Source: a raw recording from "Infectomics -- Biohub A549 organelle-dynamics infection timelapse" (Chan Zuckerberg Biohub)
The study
The archive films live A549 human lung adenocarcinoma cells carrying a fluorescent organelle reporter in 3D over time on Mantis, a label-free and light-sheet microscope. With this marker it filmed uninfected control (12 fields), Zika virus at MOI 5 (6 fields) and dengue virus at MOI 5 (12 fields).

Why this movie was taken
It is one field of the Zika condition, collected for comparison with the other conditions and not chosen for what it shows. Top panel: light-sheet fluorescence, green = G3BP1, a cytosolic protein that gathers in stress granules. The listed viral sensor (magenta) shows only background in this well, so no channel reports which cells are infected. Bottom panel: label-free phase of the same field, one plane. There are 44 frames, 27.6 min apart, from 4 h to 23.8 h after infection (taking the archive's 'hours post perturbation' as the first frame); 0.183 µm per pixel. Fluorescence is a projection that may not span the cells' whole depth, shown at gamma 0.7 with fixed contrast; the brightest parts can saturate. Bleaching, drift and focus are uncorrected. Fields of one well may overlap, so they are not independent replicates.

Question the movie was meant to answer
Does the distribution of G3BP1, or the appearance of the cells, change over these hours in a well given Zika virus, and if so when and in which cells?

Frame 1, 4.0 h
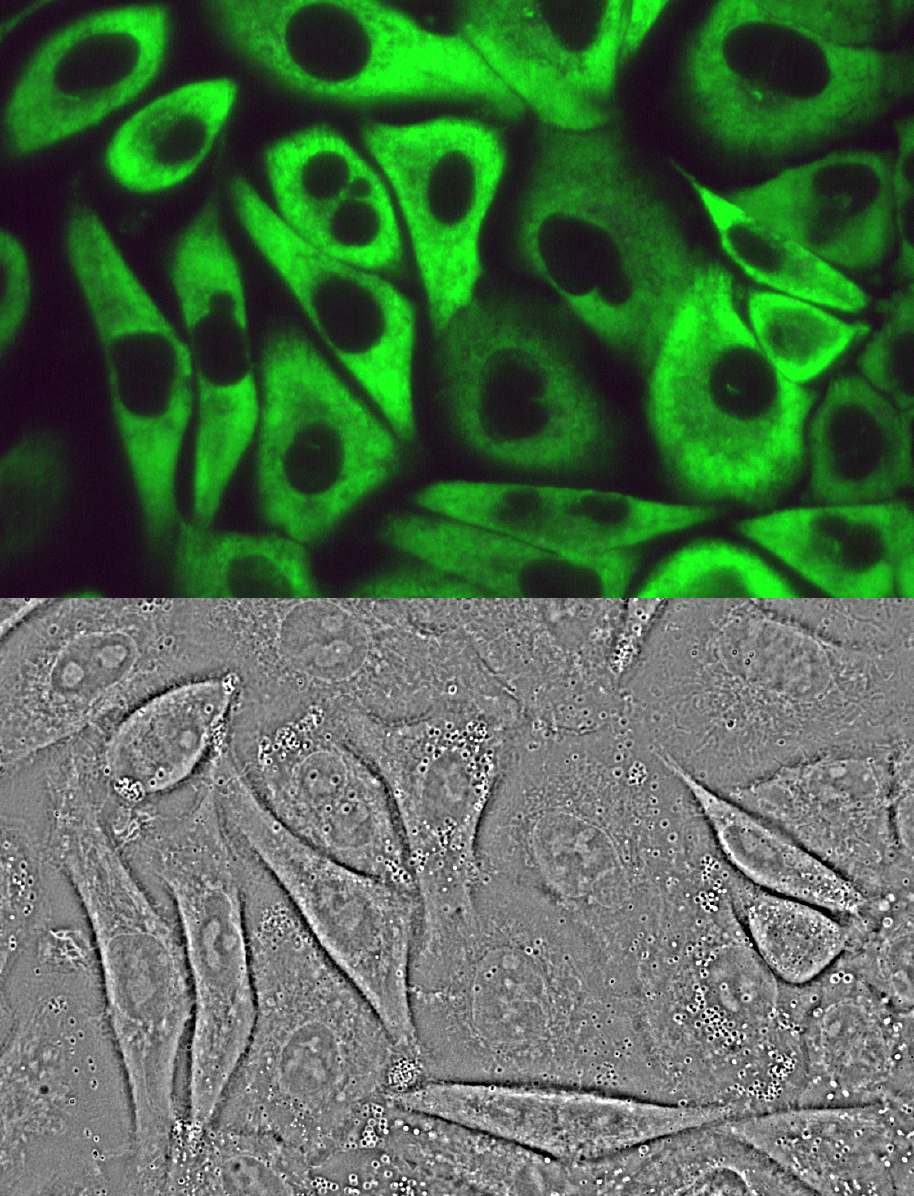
These A549 lung carcinoma cells are keeping G3BP1 dispersed through the cytoplasm, the state expected when translation runs normally. G3BP1 is an RNA-binding protein. In other work, when stress kinases such as PKR phosphorylate eIF2α and ribosomes run off mRNAs, it condenses with the freed RNA into stress granules. Zika replicates on remodelled ER and makes double-stranded RNA that can activate PKR, yet flaviviruses are also reported to restrain granule assembly and co-opt G3BP1. The movie therefore asks whether granules form, stay absent, or come and go, and whether cells round up or vacuolate.

At 4 h, G3BP1 fills every cell body without discrete bright foci and is excluded from the nuclei. Its level differs between neighbours, probably through uneven reporter expression and cell thickness. Several nuclei are indented or lobed, and thin G3BP1 streaks within a few are probably cytoplasm in folds of the nuclear envelope. One cell appears to hold two main nuclear bodies plus a smaller one, not unusual in this cancer line. Phase shows flat, spread cells beside spindle-shaped ones, intact nucleoli, and clusters of refractile droplets or vesicles, perhaps lipid droplets. Nothing yet distinguishes infected cells; entry and early replication could be under way unseen.

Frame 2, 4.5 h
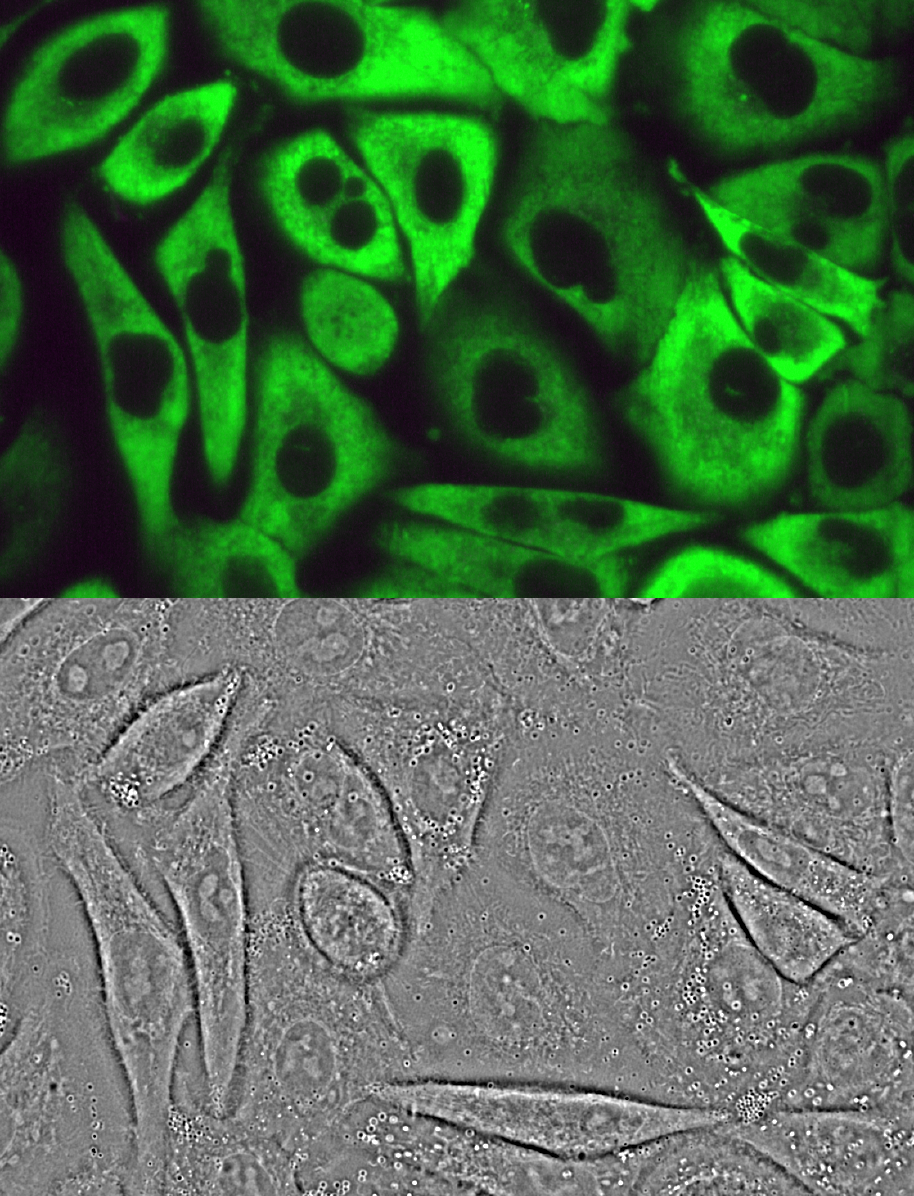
One spindle-shaped cell, lying below the cell with several nuclear bodies, has almost certainly entered mitosis. Within a single 28-minute interval it withdrew both tapered ends and rounded into a smooth oval with a thick, refractile edge. Its large nuclear void is gone: G3BP1 now fills the whole cell except for small dim patches near the centre. This fits breakdown of the nuclear envelope, which lets cytosolic G3BP1 flood in while condensed chromosomes still exclude it, so the cell is probably in prometaphase. In dividing cells generally, Cdk1 activity drives envelope breakdown, while loosened adhesions and a stiffened actin cortex cause rounding. Rounding before death is the alternative, but there is no blebbing or fragmentation; two daughters would settle it.

G3BP1 here has changed compartments rather than condensed, and the neighbours keep it diffuse with their nuclei intact. This shape change therefore should not be counted as a viral effect.

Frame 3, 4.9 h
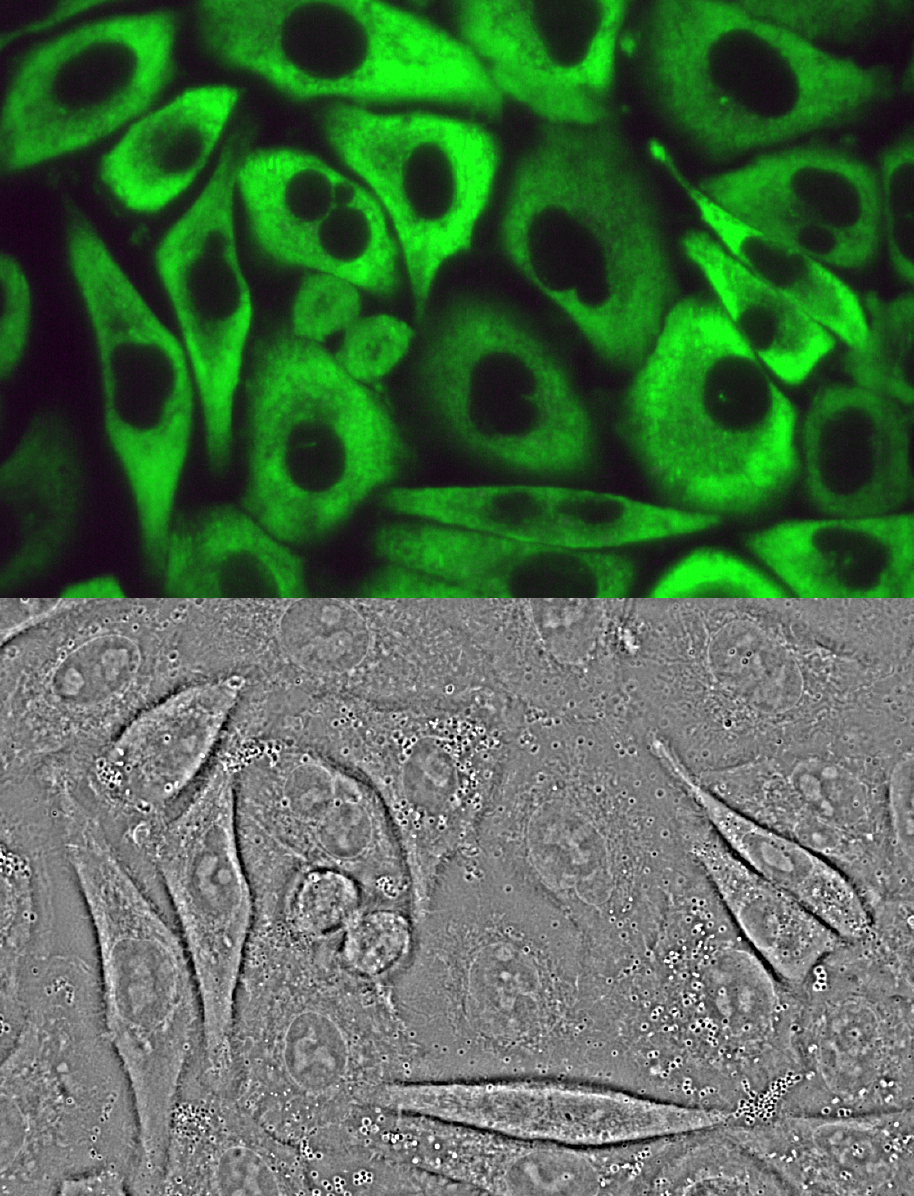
The rounded cell has divided, which confirms mitosis and rules out rounding before death. Where there was one oval there are now two small, similar-sized, refractile daughters meeting at a narrow contact, so the cleavage furrow has ingressed; whether a midbody still links them cannot be resolved. Going from a spread interphase cell to two daughters within about 55 minutes means the spindle checkpoint was satisfied without obvious delay. At 4.5 h the cell may therefore have been nearer metaphase than prometaphase.

Each daughter still lacks a clear nuclear void. G3BP1 surrounds only small dim central patches, partly ring-like in one daughter, probably compact telophase chromosomes. As envelopes reform and nuclei expand, they should exclude G3BP1 again.

Neighbouring cells edge into new positions, and the multinucleated cell spreads to one side with its nuclear bodies intact. G3BP1 remains diffuse in all of them, without convincing stress granules, so there is no visible viral effect yet.

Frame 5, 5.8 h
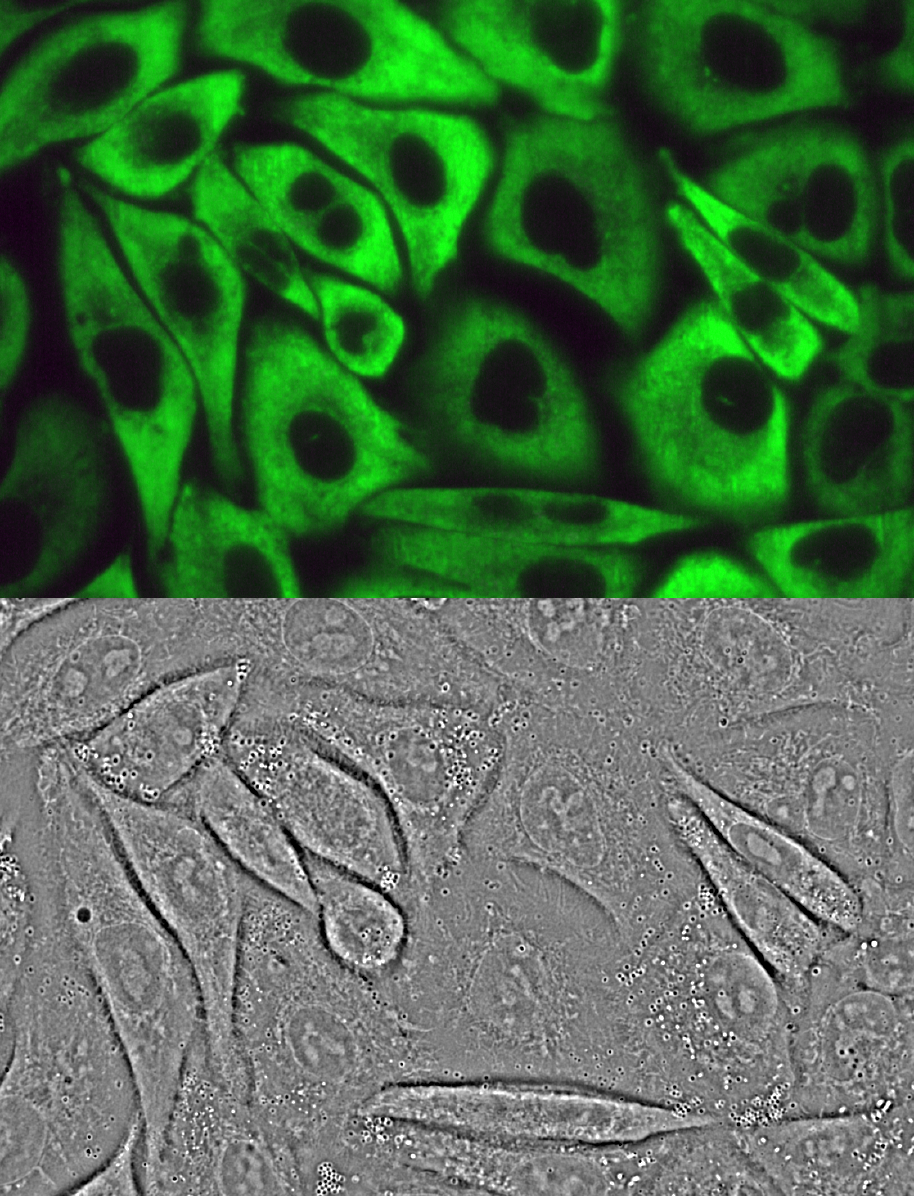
The two daughters have moved from telophase into early G1, and by 5.4 h each had rebuilt a nuclear compartment. G3BP1, which filled them almost evenly at 4.9 h, is now excluded from irregular, lobed central voids, as predicted for re-formed envelopes. The strands crossing these voids are probably cytoplasm in folds or between lobes of nuclei not yet smoothed. The daughters' stronger cytoplasmic signal probably reflects this exclusion and their changing shape within the imaged depth, more than new protein.

The sisters are respreading differently: one elongates and wedges between the neighbouring spindle cell and the multinucleated cell, while the other extended a tail by 5.4 h, then withdrew it and is compact again. They still touch, though abscission cannot be judged.

The multinucleated cell has narrowed and its edge is more refractile, suggesting contraction or thickening; its smallest nuclear body is no longer visible, perhaps having shifted in depth. Neither daughters nor neighbours form convincing stress granules.

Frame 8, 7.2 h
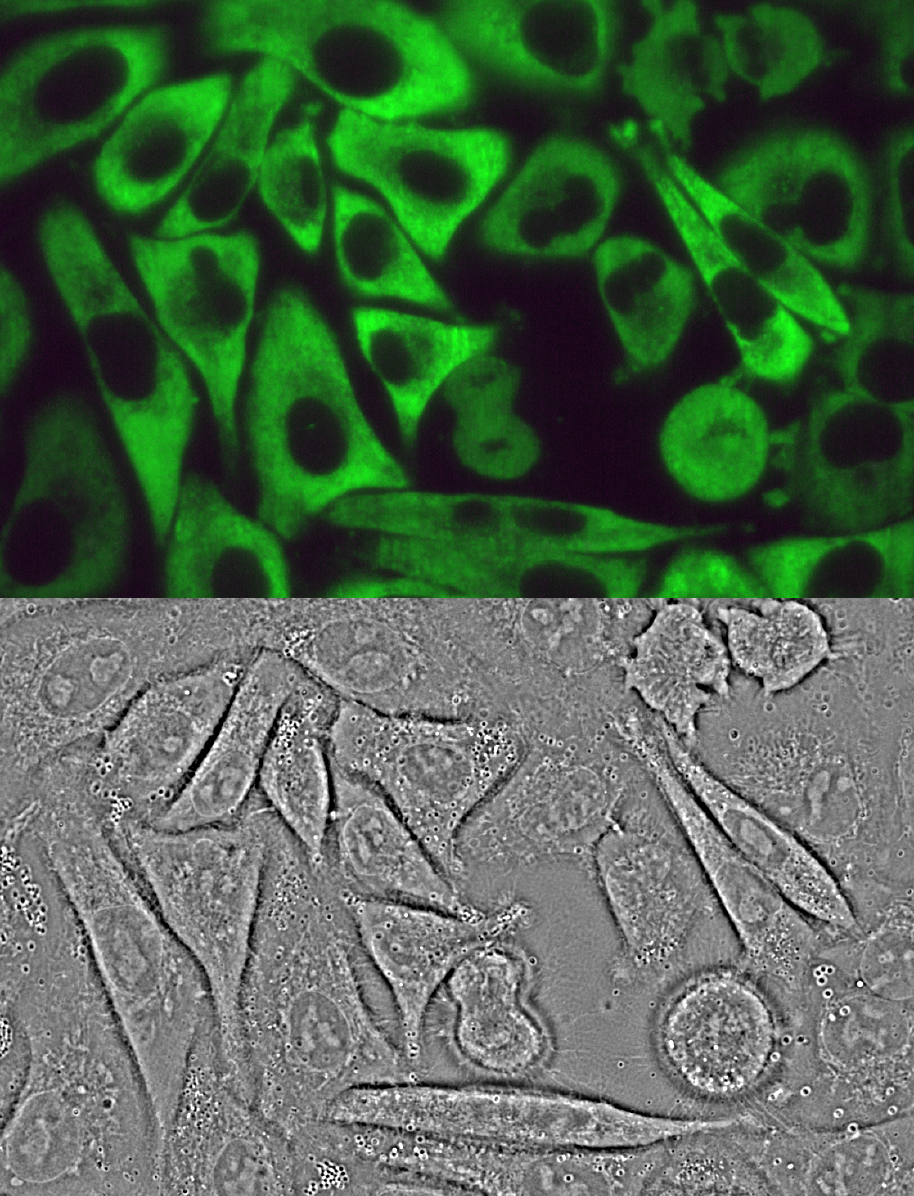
A burst of mitosis now dominates this field: five cells enter or pass through division in 1.4 h. The multinucleated cell is rounded by 6.3 h and two daughters by 6.8 h, each with one main nuclear void at 7.2 h. Its earlier contraction was therefore probably premitotic rounding, and its bodies may have been lobes of one nucleus. A flat neighbour has also divided and rebuilt nuclei; another is a furrowing dumbbell; one below the paired spindle cells is round, its dim central slit probably a metaphase plate. A fifth produced two blebbing daughters, which suggests cortical contractility at mitotic exit rather than death. Partial cell-cycle synchrony from plating or inoculation could explain the cluster, as could chance.

G3BP1 dims as it mixes into the former nuclear space and strengthens as nuclei re-form, without granules. Bright blobs at a spindle cell's tip are probably protruding cytoplasm. The first sisters have separated, with new daughters between them, so abscission is probably complete. No viral effect is evident.

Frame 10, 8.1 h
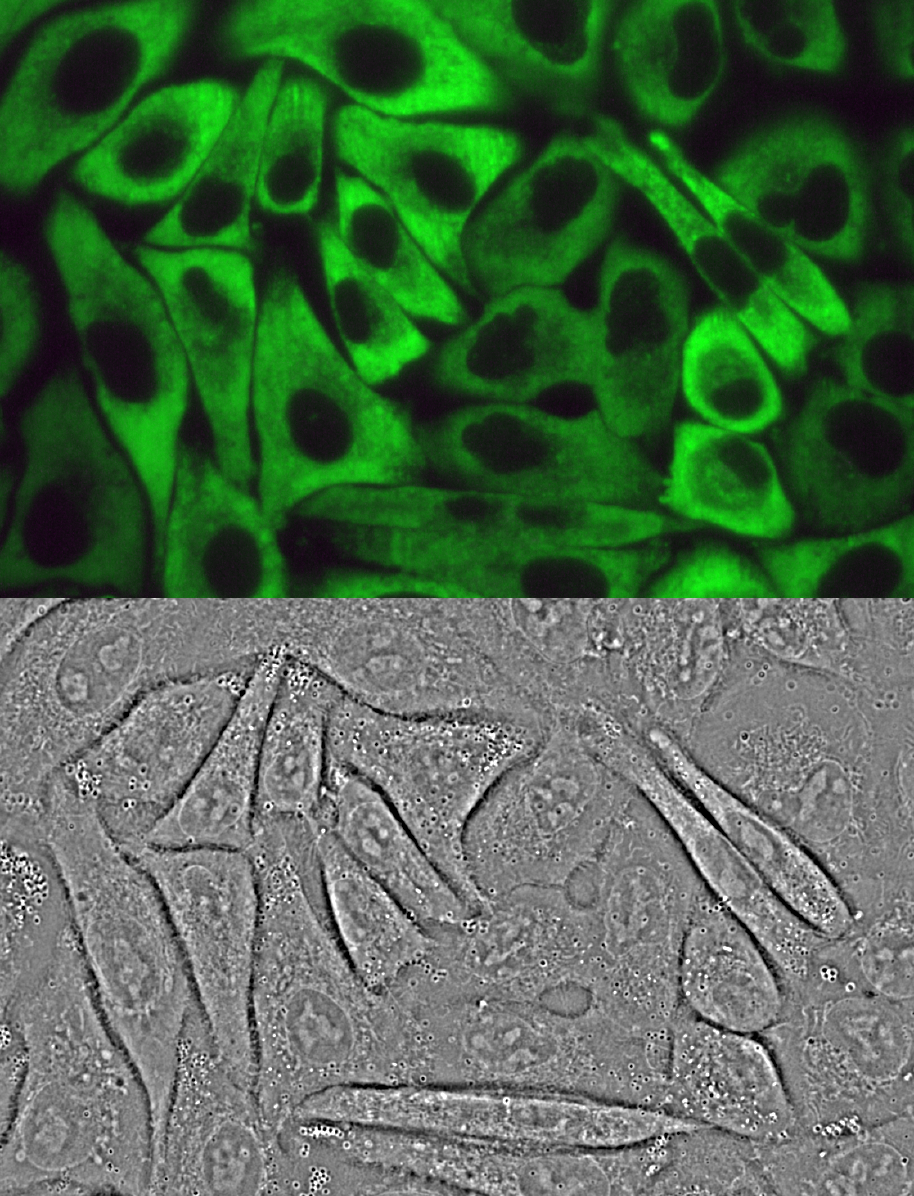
The mitotic wave is resolving into early G1. The round cell did divide, supporting its metaphase reading: by 7.7 h two daughters surrounded small dim patches, and by 8.1 h each has a clear nuclear void. A rounded, intermediate-intensity zone beside each void is probably organelle-rich cytoplasm or part of a still-folded nucleus.

The dumbbell finished cleavage, and its daughters had flattened and rebuilt nuclei by 7.7 h. With their neighbours they spread into the open space, shrinking it to small gaps, as expected when adhesions and protrusions return after mitosis. The metaphase cell's daughters remain compact and brighter, probably partly because they are thicker. The blebbing pair also respread with intact nuclei, confirming that their blebs were transient, not apoptotic.

A wedge-shaped neighbour retracted its tips into an oval, then elongated again while keeping its nucleus, so this was motility or contraction rather than mitosis. G3BP1 stays diffuse, without convincing granules; no viral effect is evident.

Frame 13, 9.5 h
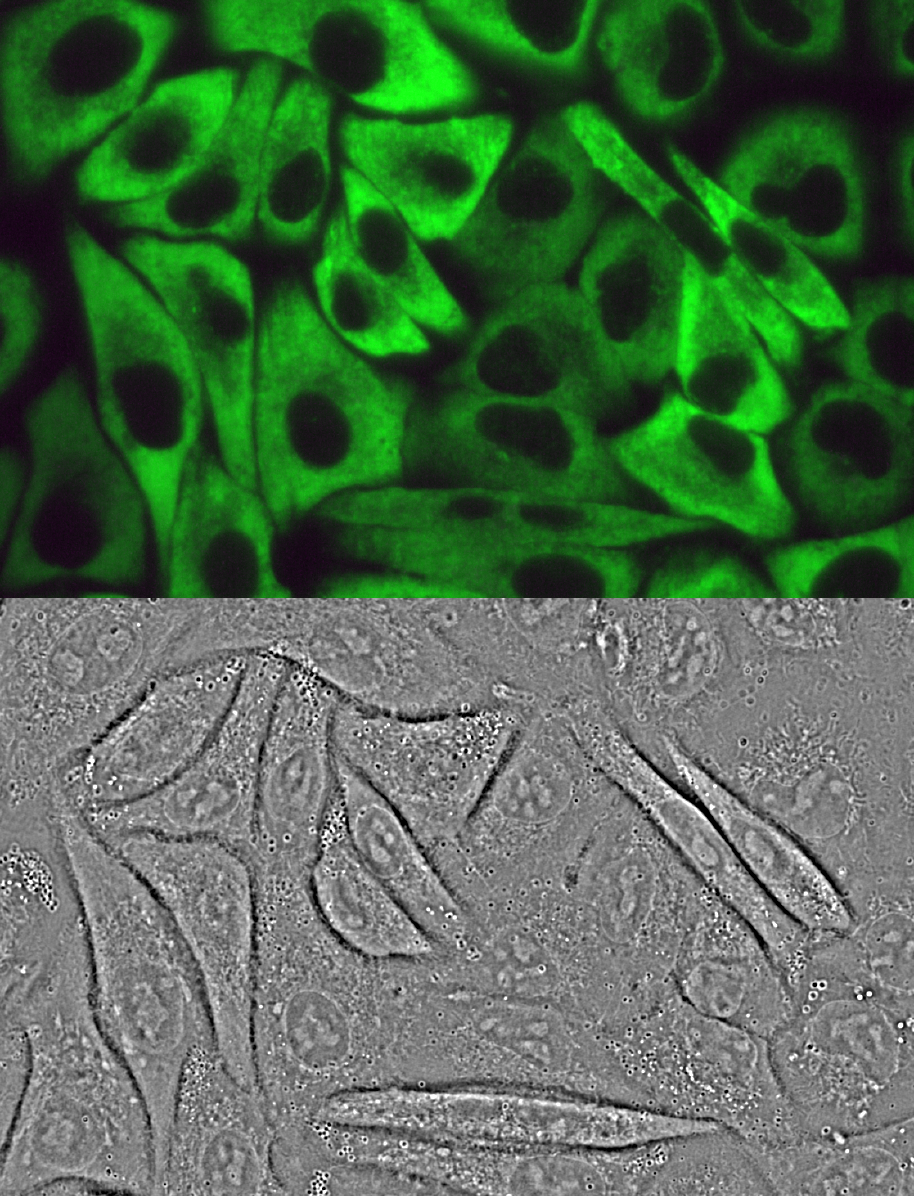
The recently divided cells are completing their return to interphase architecture, and no new cell visibly enters mitosis, so the burst has subsided for now. The compact daughters of the metaphase cell have flattened: their refractile rims fade, and by 9.1 h the lower one pushes a broad lamella into the space beside its dim neighbours, as expected when new adhesions let Rac- and Arp2/3-type actin protrusion resume. Their nuclear voids enlarge, and the intermediate zones beside them disappear, perhaps as a clustered organelle region dispersed or the nucleus unfolded.

Several dim, flat cells had deeply scalloped nuclei at 8.1 h. Two of these are now nearly smooth ovals, consistent with continued nuclear expansion after mitosis. These cells closed most gaps by 9.1 h, though one then pulled back slightly, reopening a small space.

G3BP1 remains diffuse; a few faint perinuclear specks are too weak and inconstant to call stress granules. At 9.5 h there is no visible response attributable to Zika, though this cannot exclude infection.

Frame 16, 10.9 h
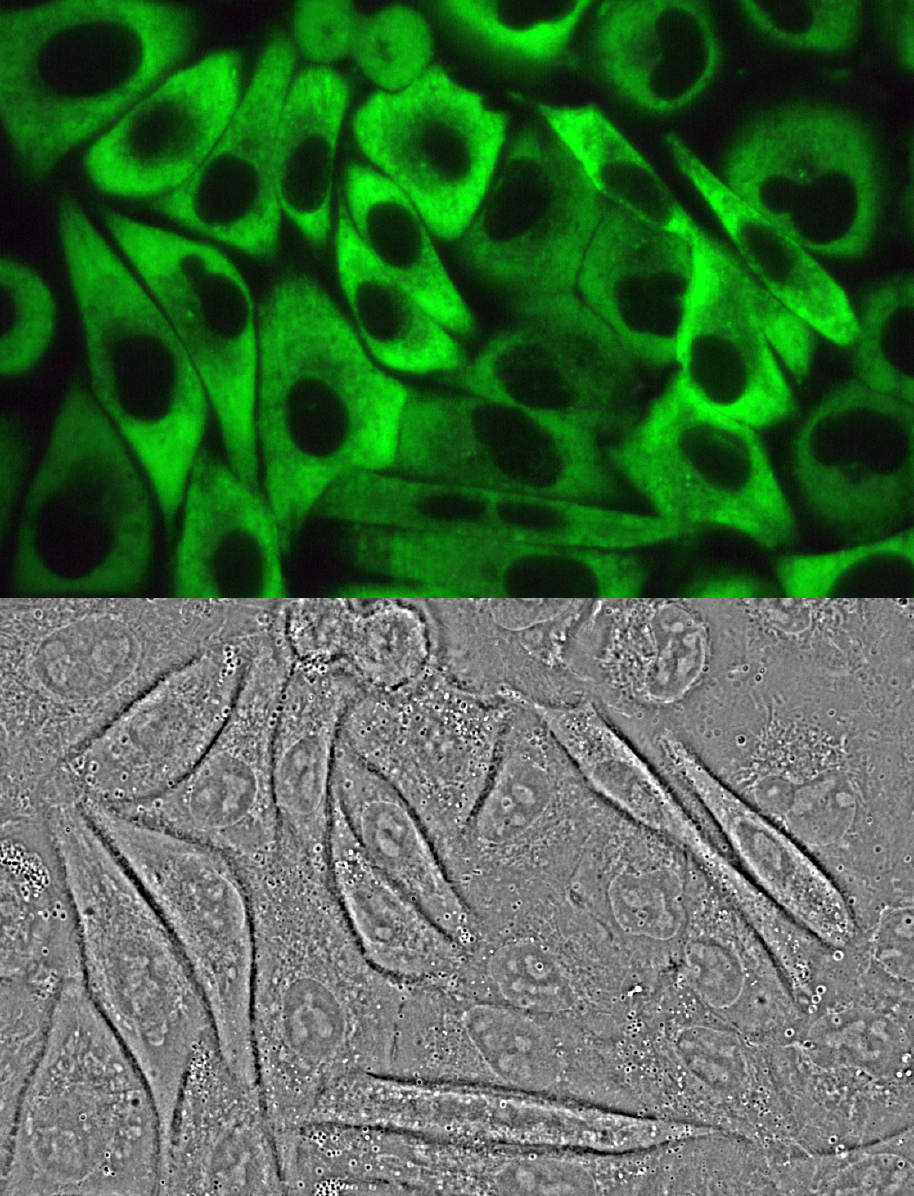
Division has resumed: the large, broad cell along the upper edge goes from an intact interphase nucleus at 10.0 h to two round daughters at 10.9 h. At 10.4 h it was a refractile oval whose nuclear void had been lost to G3BP1, which fits envelope breakdown. The daughters have only faint central dimming, so their nuclei have probably not yet rebuilt. They are dimmer than their parent, probably because G3BP1 has mixed into nuclear space and the rounded cells extend beyond the imaged depth. The triangular neighbour below broadens toward the vacated space.

The longer of the paired spindle cells is migrating: its nucleus and cell body have advanced toward its upper end, leaving a thin trailing tail, probably through actomyosin-driven nuclear translocation. The dim flat cells press together until only narrow seams separate some of them.

Faint perinuclear specks in these dim cells vary between frames and could be vesicles or small condensates; cytoplasmic G3BP1 stays diffuse. Continued division and motility show no overt viral damage.

